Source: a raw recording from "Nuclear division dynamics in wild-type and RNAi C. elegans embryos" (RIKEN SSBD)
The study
A collection of 3D time-lapse recordings of early C. elegans embryos, either wild type (N2) or with one gene silenced by RNAi, made to measure nuclear division dynamics.

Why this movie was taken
It is one recording of many, from an embryo after RNAi of par-2 (F58B6.3); it was not selected for what it shows and may be uneventful. Imaging is label-free DIC, so there is no fluorescent marker and grey levels do not report any molecule. The six panels (three across, two down, in reading order) are six focal planes of the same embryo, 3.5 µm apart, so a nucleus can pass from one panel to the next. Scale 0.158 µm per pixel. 180 frames, 40 s apart, from 0 to 119.3 min of recording; time since fertilisation is not recorded. Anterior is not marked. Each frame was shrunk and divided by its median brightness, so overall brightness changes over time cannot be read. 26 frames are missing from this copy and are black; these are gaps, not events. How well the RNAi worked in this embryo is not stated.

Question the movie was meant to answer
When, where and in what orientation do nuclei and cells divide in an early embryo after par-2 RNAi, and do these divisions differ from those in wild type?

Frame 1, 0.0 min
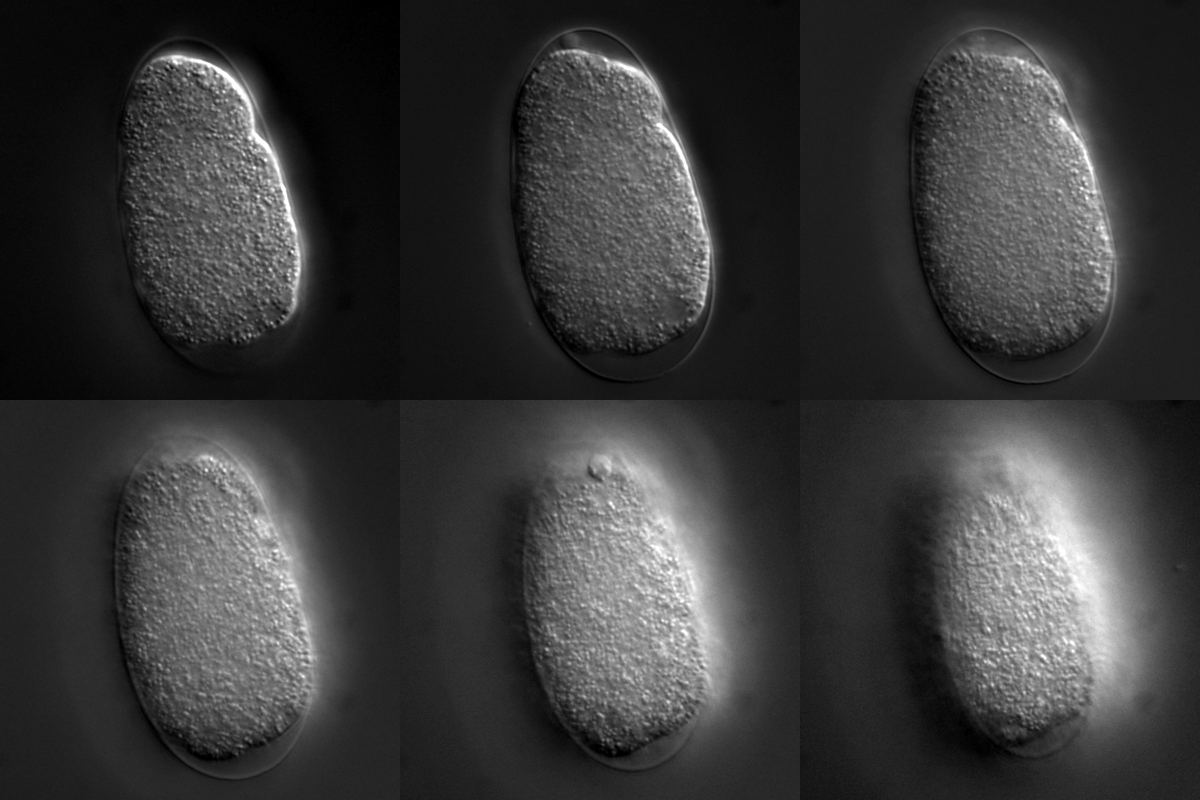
The system is a one-cell *C. elegans* zygote, its yolk-granule-packed cytoplasm enclosed by an eggshell. In wild type, the sperm centrosome and its microtubules cue polarity after meiosis: cortical actomyosin contracts and flows toward the future anterior, carrying PAR-3, PAR-6 and PKC-3, while PAR-2 occupies the posterior cortex and keeps them out. That asymmetry makes pulling on the mitotic spindle stronger toward the posterior, so the zygote divides into a larger AB and a smaller P1. AB then divides first, across the long axis, and P1 about 2 min later (PMC7859328), along it. Known par-2 loss lets the anterior PARs spread back, giving more equal daughters that divide nearly together, often both with transverse spindles. The movie tests how far this embryo follows that pattern.

The zygote is undivided. One small, faint granule-poor patch lies against the cortex near the broader end and may be the sperm pronucleus starting to form; no oocyte pronucleus is visible. The zygote is therefore probably finishing meiosis or just past it. A small rounded body at the narrower end is probably a polar body, which would tentatively make that end anterior. The cortex is indented on one flank near this end, so it is probably already contractile; one frame cannot separate early ruffling from a static irregularity.

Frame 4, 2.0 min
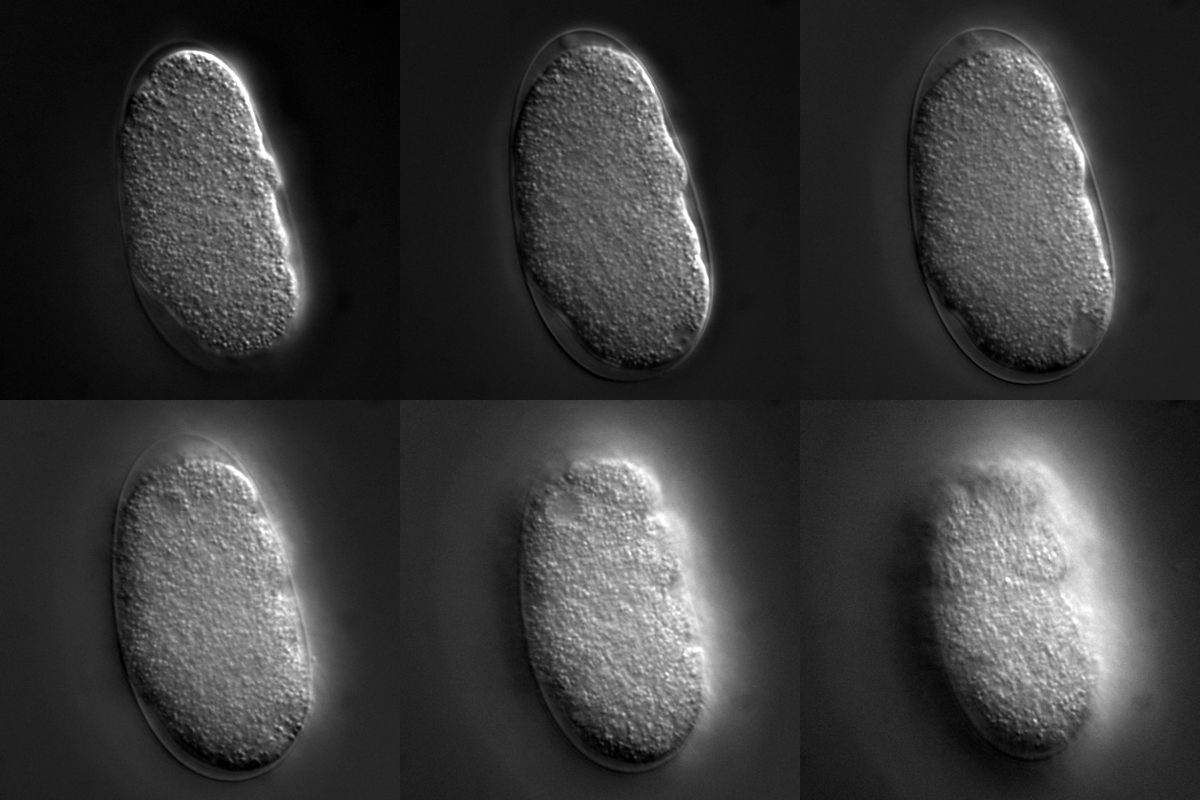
The zygote has left meiosis and is in the pronuclear stage, with an actively contractile cortex. A smooth, granule-free disc lies close to the cortex at the broader end and is probably the sperm pronucleus; a second, near the polar-body end in a deeper plane from about 1.3 min, is probably the oocyte pronucleus. They exclude yolk granules as their envelopes import protein and swell. This placement strengthens the guess that the polar-body end is anterior.

The flank indentation was not static: within 2 min it gave way to several shallower ones toward mid-embryo, and the posterior surface pulled away from the eggshell on one side. Actomyosin contraction probably drives this ruffling. In other work the sperm cue still starts cortical flow without PAR-2, which mainly maintains polarity, so ruffling here does not show whether the RNAi worked.

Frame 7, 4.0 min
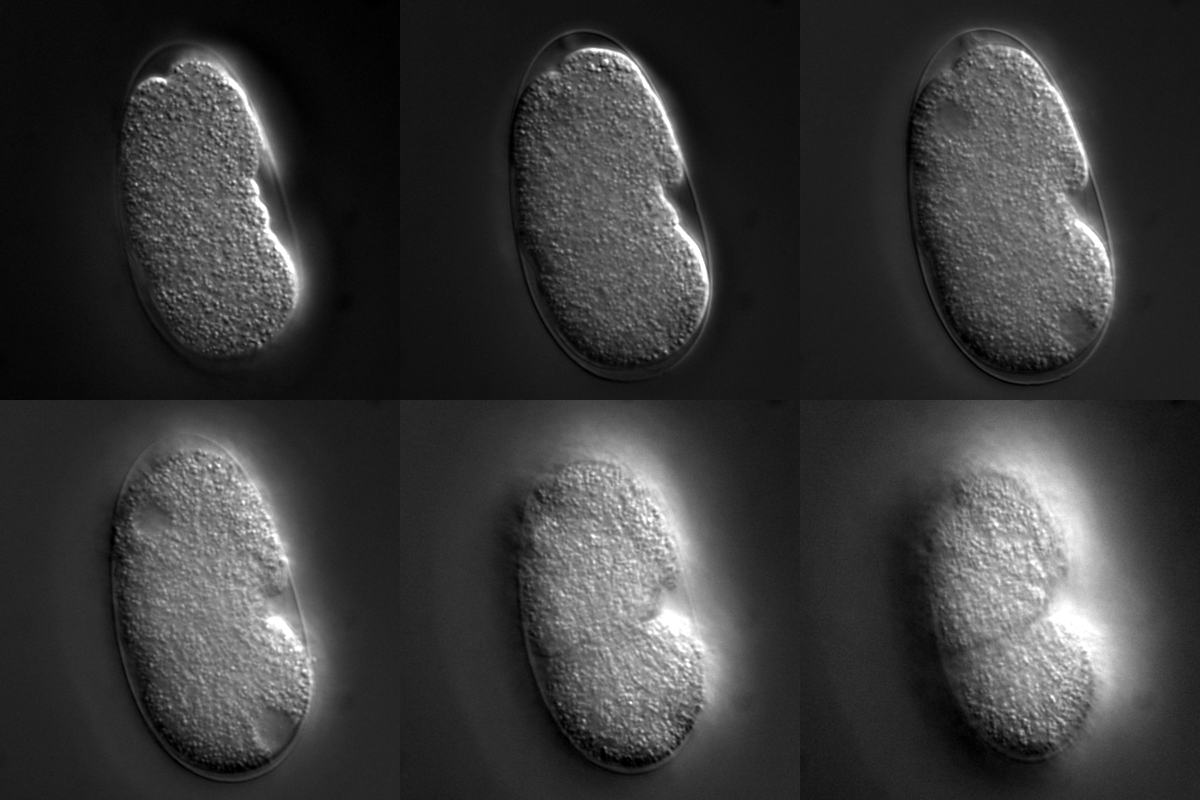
The zygote is forming a pseudocleavage furrow, a transient constriction probably made by actomyosin at the edge of the contractile anterior cortex. By 2.7 min the shallow flank indentations had begun to resolve into one dominant mid-embryo cleft. By 4.0 min it bites deep on that flank, and in the deepest plane a crease crosses the whole width. The opposite flank shows little ingression in the middle planes, so the furrow is lopsided. This is not cytokinesis: two interphase-like pronuclei remain far apart, with no spindle.

A new notch also opens beside the polar-body end at about 2.7 min and is still there at 4.0 min, while the posterior outline is mostly smooth. That contrast suggests contractility is still anteriorly biased, fitting a sperm cue that acts without PAR-2, though partial knockdown would look the same.

The oocyte pronucleus has shifted about one to two planes toward the sperm pronucleus's depth but hardly moved posteriorly. The sperm pronucleus stays at the posterior cortex and now spans two planes, so it is probably still swelling.

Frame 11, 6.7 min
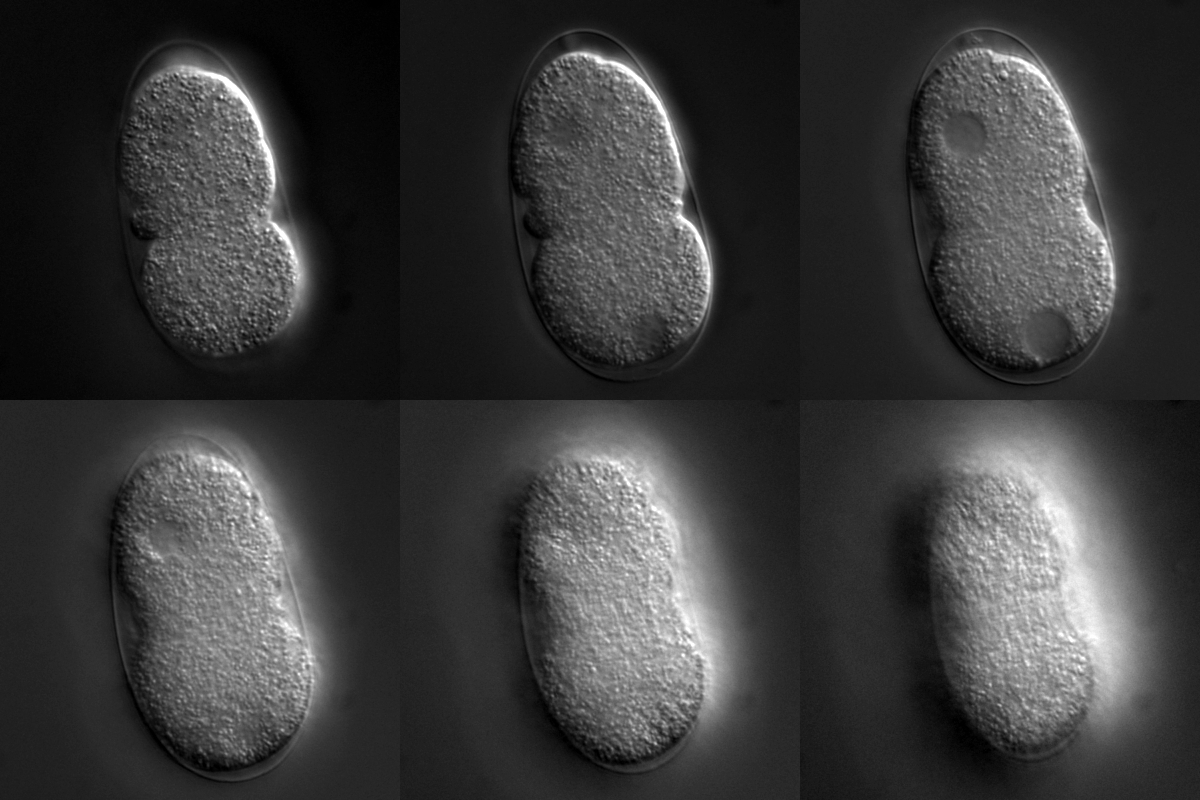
The pseudocleavage furrow is redistributing its constriction around the zygote while both pronuclei swell and detach from the cortex. At 4.7 to 5.3 min the crease cuts right across the two deepest planes, but by 6.7 min it has nearly vanished there. In the shallowest planes the previously uncut flank starts to indent around 5.3 to 6.0 min, and the furrow becomes a two-sided waist. The contractile actomyosin band is probably uneven, tightening and relaxing locally. A small rounded body sits in the new cleft, perhaps a cortical bleb, or a polar body.

The notch beside the polar-body end was gone by 4.7 min and the anterior cortex is now smooth, so ruffling there is subsiding, as in wild type at this stage.

The oocyte pronucleus has begun moving inward and posteriorly, by only a few micrometres, still far from its partner. The sperm pronucleus has left the flank cortex and shifted about one plane shallower. Microtubules from its centrosomes probably drive both movements. Nothing yet distinguishes par-2 loss.

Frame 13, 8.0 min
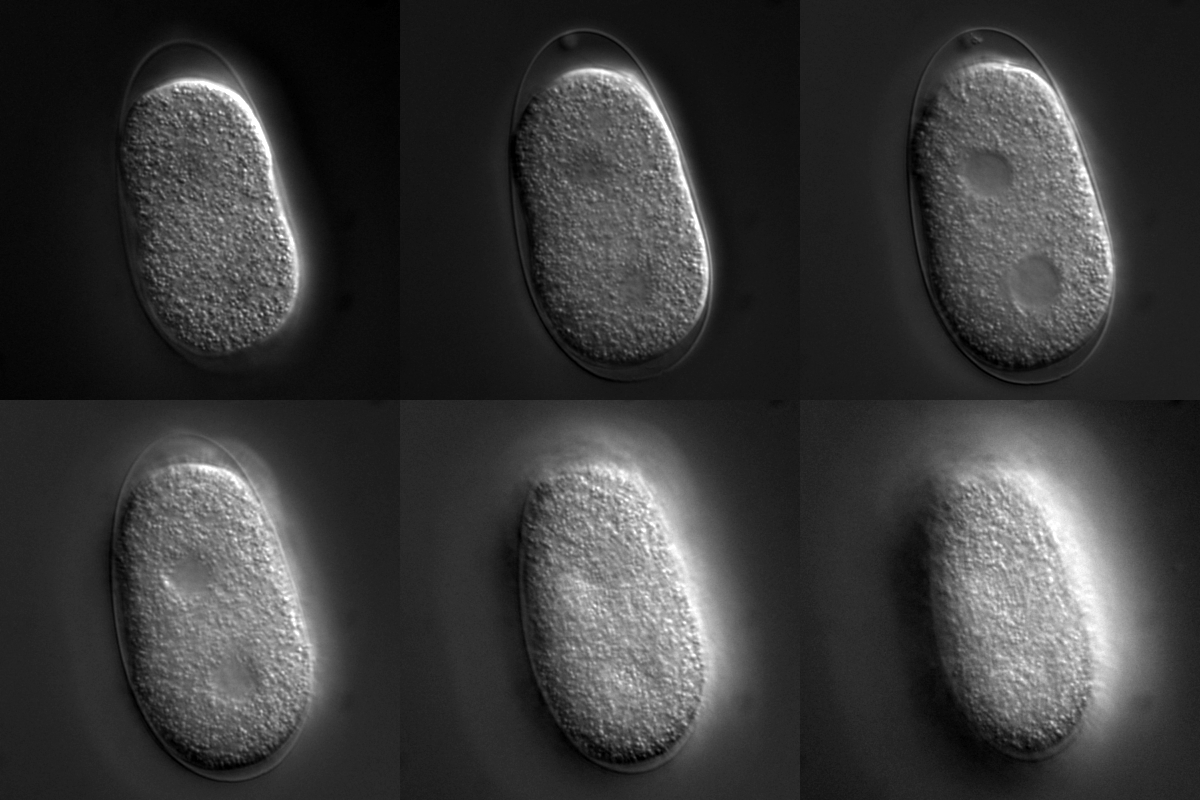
The zygote is relaxing its pseudocleavage furrow as pronuclear migration speeds up. The waist is shallower at 7.3 min and nearly gone by 8.0 min, leaving slight residual indentation in the shallowest plane, so contractile tension at mid-embryo has probably dropped. As the cell smooths into a shorter ellipse, its anterior surface draws away from the eggshell, leaving a polar body there. The rounded body in the cleft vanished with the furrow, which favours a resorbed cortical bleb over a second polar body.

The pronuclei nearly halve their separation, from about 34 to 19 µm. The oocyte pronucleus moves about 7 µm and the sperm pronucleus 8–9 µm, each further in the second 40 s than the first. Dynein probably hauls the oocyte pronucleus along microtubules from the sperm centrosomes, while those asters probably push or pull the sperm pronucleus inward. In wild type the oocyte pronucleus usually travels further and they meet posteriorly; the large sperm share of the movement here could bring a more central meeting, but does not by itself show par-2 loss.

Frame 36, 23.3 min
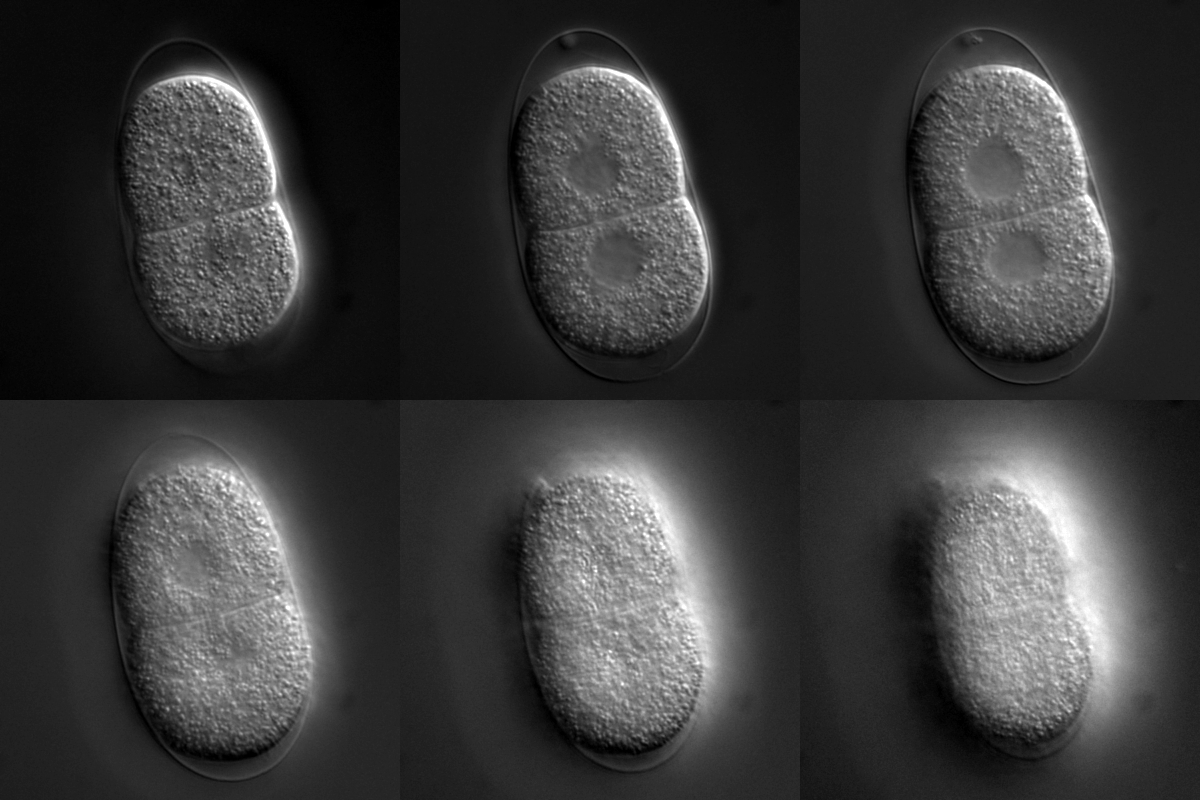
The zygote has completed its first mitosis, and both daughters are back in interphase. The pronuclei met at mid-embryo by 8.7 min, the more central meeting suspected earlier. Between 8.7 and 11.3 min the pair turned until the two lay side by side across the embryo, as centrosomes, which cannot be seen here, probably swung onto the long axis. Their outlines dissolved from about 12.0 min into a granule-poor spindle region lying along that axis by 13.3 min. At 16.0 min two clear zones had separated along it in anaphase, centred near mid-length, and one flank had begun to furrow. The actomyosin ring, probably cued by the spindle midzone, cut through by about 18.0 min. The cells then flattened together and rebuilt round nuclei, now about 8–9 µm wide and close to the new membrane.

The anterior cell takes roughly 53–54% of the length but only about half the mid-plane area, against about 60% of the area in a wild-type embryo of the same collection. With similar-sized nuclei, this suggests weakened posterior pulling and fits par-2 loss, though one size ratio cannot settle it. The next test is whether these cells divide together and both transversely.

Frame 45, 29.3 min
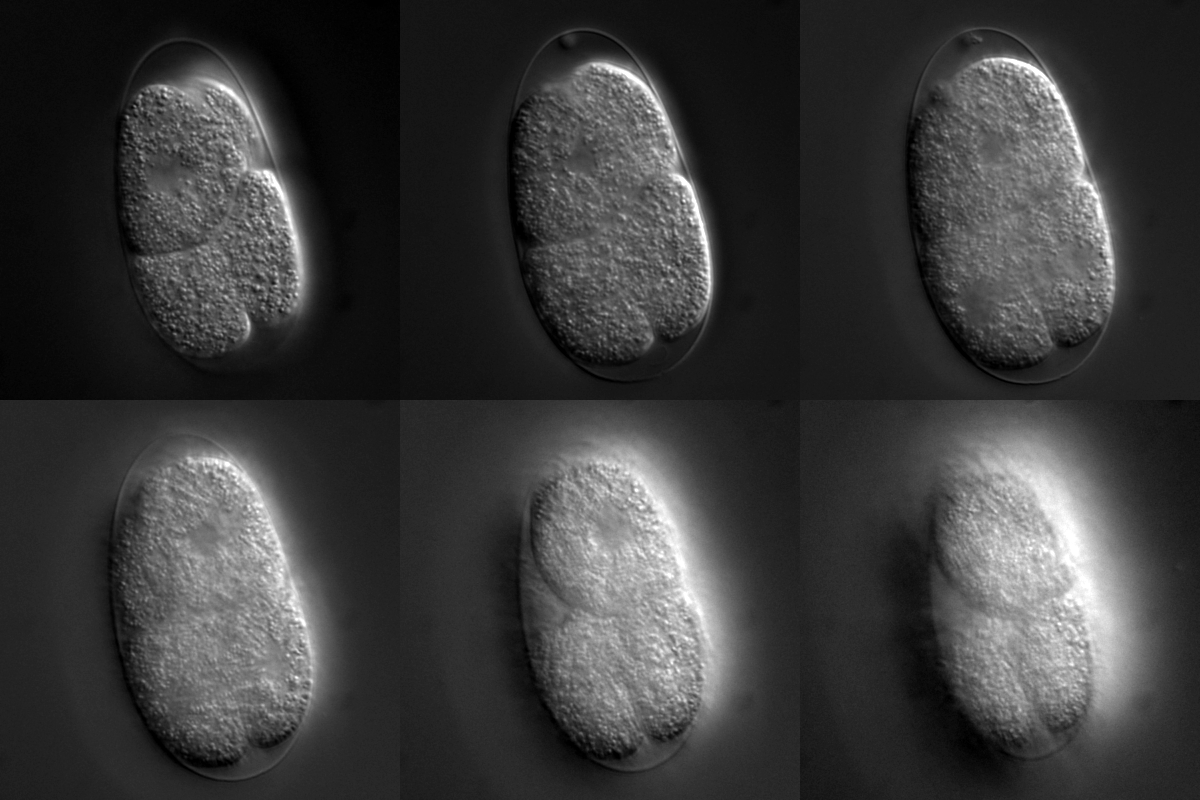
Both cells have divided almost in synchrony, each transverse to the long axis, answering the last note's test in favour of par-2 loss. Their nuclei are still distinct at 26.0 min and dissolve together by 28.0 min, with no lag measurable at 40 s sampling. From 27.3 min the posterior spindle forms a clear band straight across its cell. A longitudinal furrow cuts in from the posterior pole from 28.7 min and is deep between two clear zones at 29.3 min. The anterior spindle points through depth: its clear zones now lie in the shallowest and fifth planes, so most of its furrow is nearly face-on. A notch has opened in the anterior surface, probably its edge, but its completion is uncertain.

In wild type, P1 divides about two minutes after AB (PMC7859328), and its centrosome–nucleus complex first rotates onto the long axis. This posterior cell never aligned that way. Probably anterior PARs spread over its cortex, blocking rotation and equalising cell-cycle regulators between the sisters.

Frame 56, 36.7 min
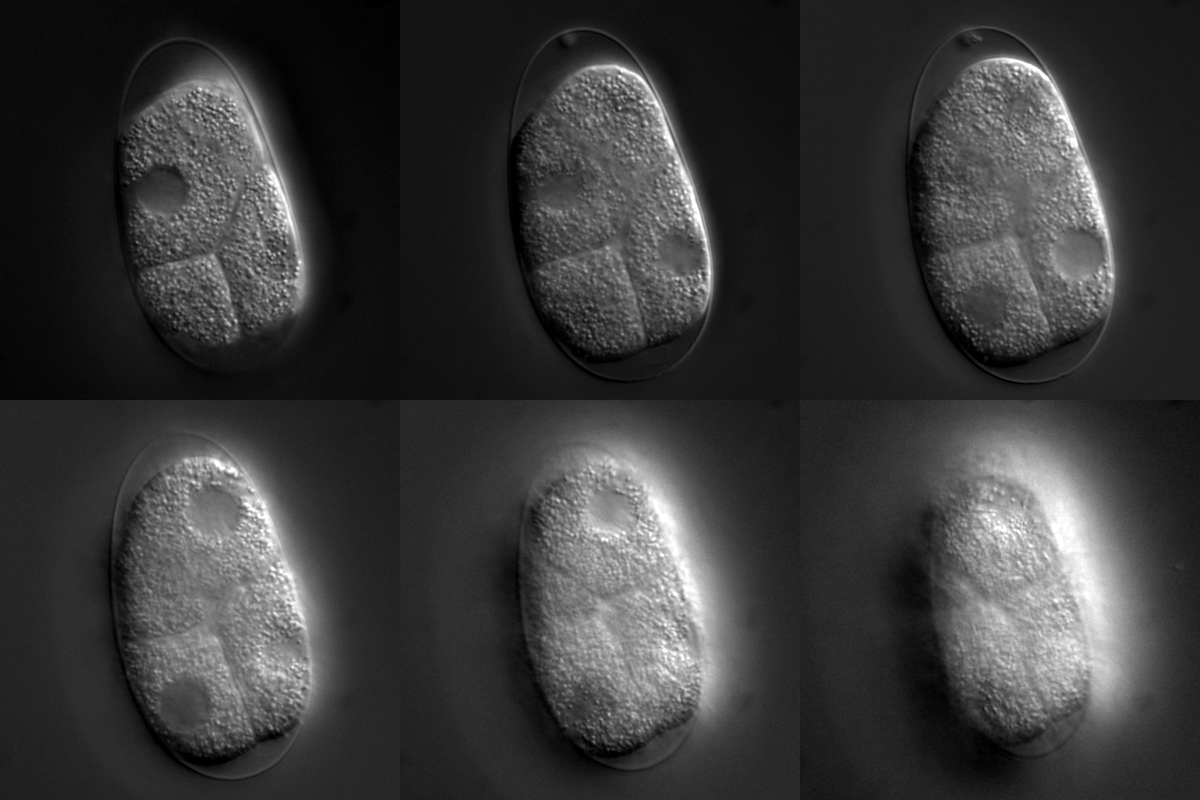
The embryo has finished its second round of division and entered four-cell interphase. A continuous membrane separates the posterior daughters by 30.7 min. The anterior sisters divided through depth, so much of their boundary lies nearly face-on, but a notch in the anterior surface and an oblique boundary in the shallow planes at 30.7–32 min show that they too have cleaved.

Nuclear envelopes probably re-form and import protein while chromatin decondenses. Smooth posterior nuclei appear beside the new membrane by about 32 min; clear anterior discs follow at 33–34 min, though viewing that spindle end-on could create the apparent lag. All four nuclei are now about 7.5–8.5 µm wide, and the posterior pair has moved off the shared membrane.

The mitotically rounded cells also relax and press together, probably through falling cortical tension plus adhesion: the flank and posterior clefts flatten by 35–36.7 min. Both pairs become skewed, with the shallow anterior nucleus ending about 11 µm posterior to its sister, perhaps from packing inside the eggshell. The resulting crossed transverse pairs, with similar nuclei, differ from the wild-type rhomboid and further support par-2 loss.

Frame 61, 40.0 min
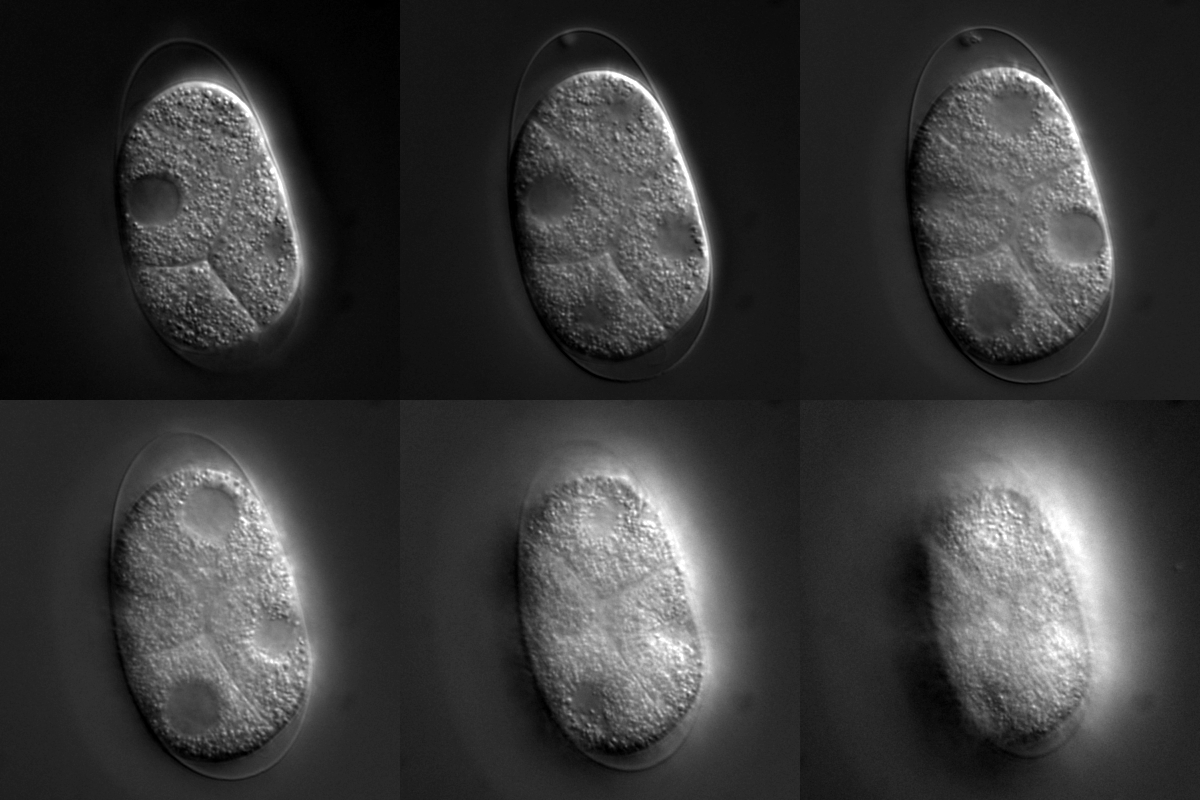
The four cells are repacking within the eggshell while in interphase, turning the crossed pairs into an arrangement close to the wild-type rhomboid. One posterior sister slides forward along the flank, its nucleus moving about 2–3 µm anteriorly, while the other takes over the posterior pole. Their shared membrane tilts from nearly longitudinal to oblique and the notch at its outer end flattens. The deep anterior nucleus and the polar posterior nucleus also shift roughly one plane shallower.

By 39.3–40.0 min the oblique boundary between the anterior sisters is sharp in the middle planes, as those cells flatten against each other. The likely drivers are cortical tension and adhesion, which favour compact contacts in a confined space.

This weakens the last note: final packing alone is poor evidence for par-2 loss, whereas the transverse, near-synchronous divisions still support it. All four nuclei remain round and similar, with no spindle. Whether they enter mitosis together is the next test; wild-type AB daughters lead EMS, then P2.

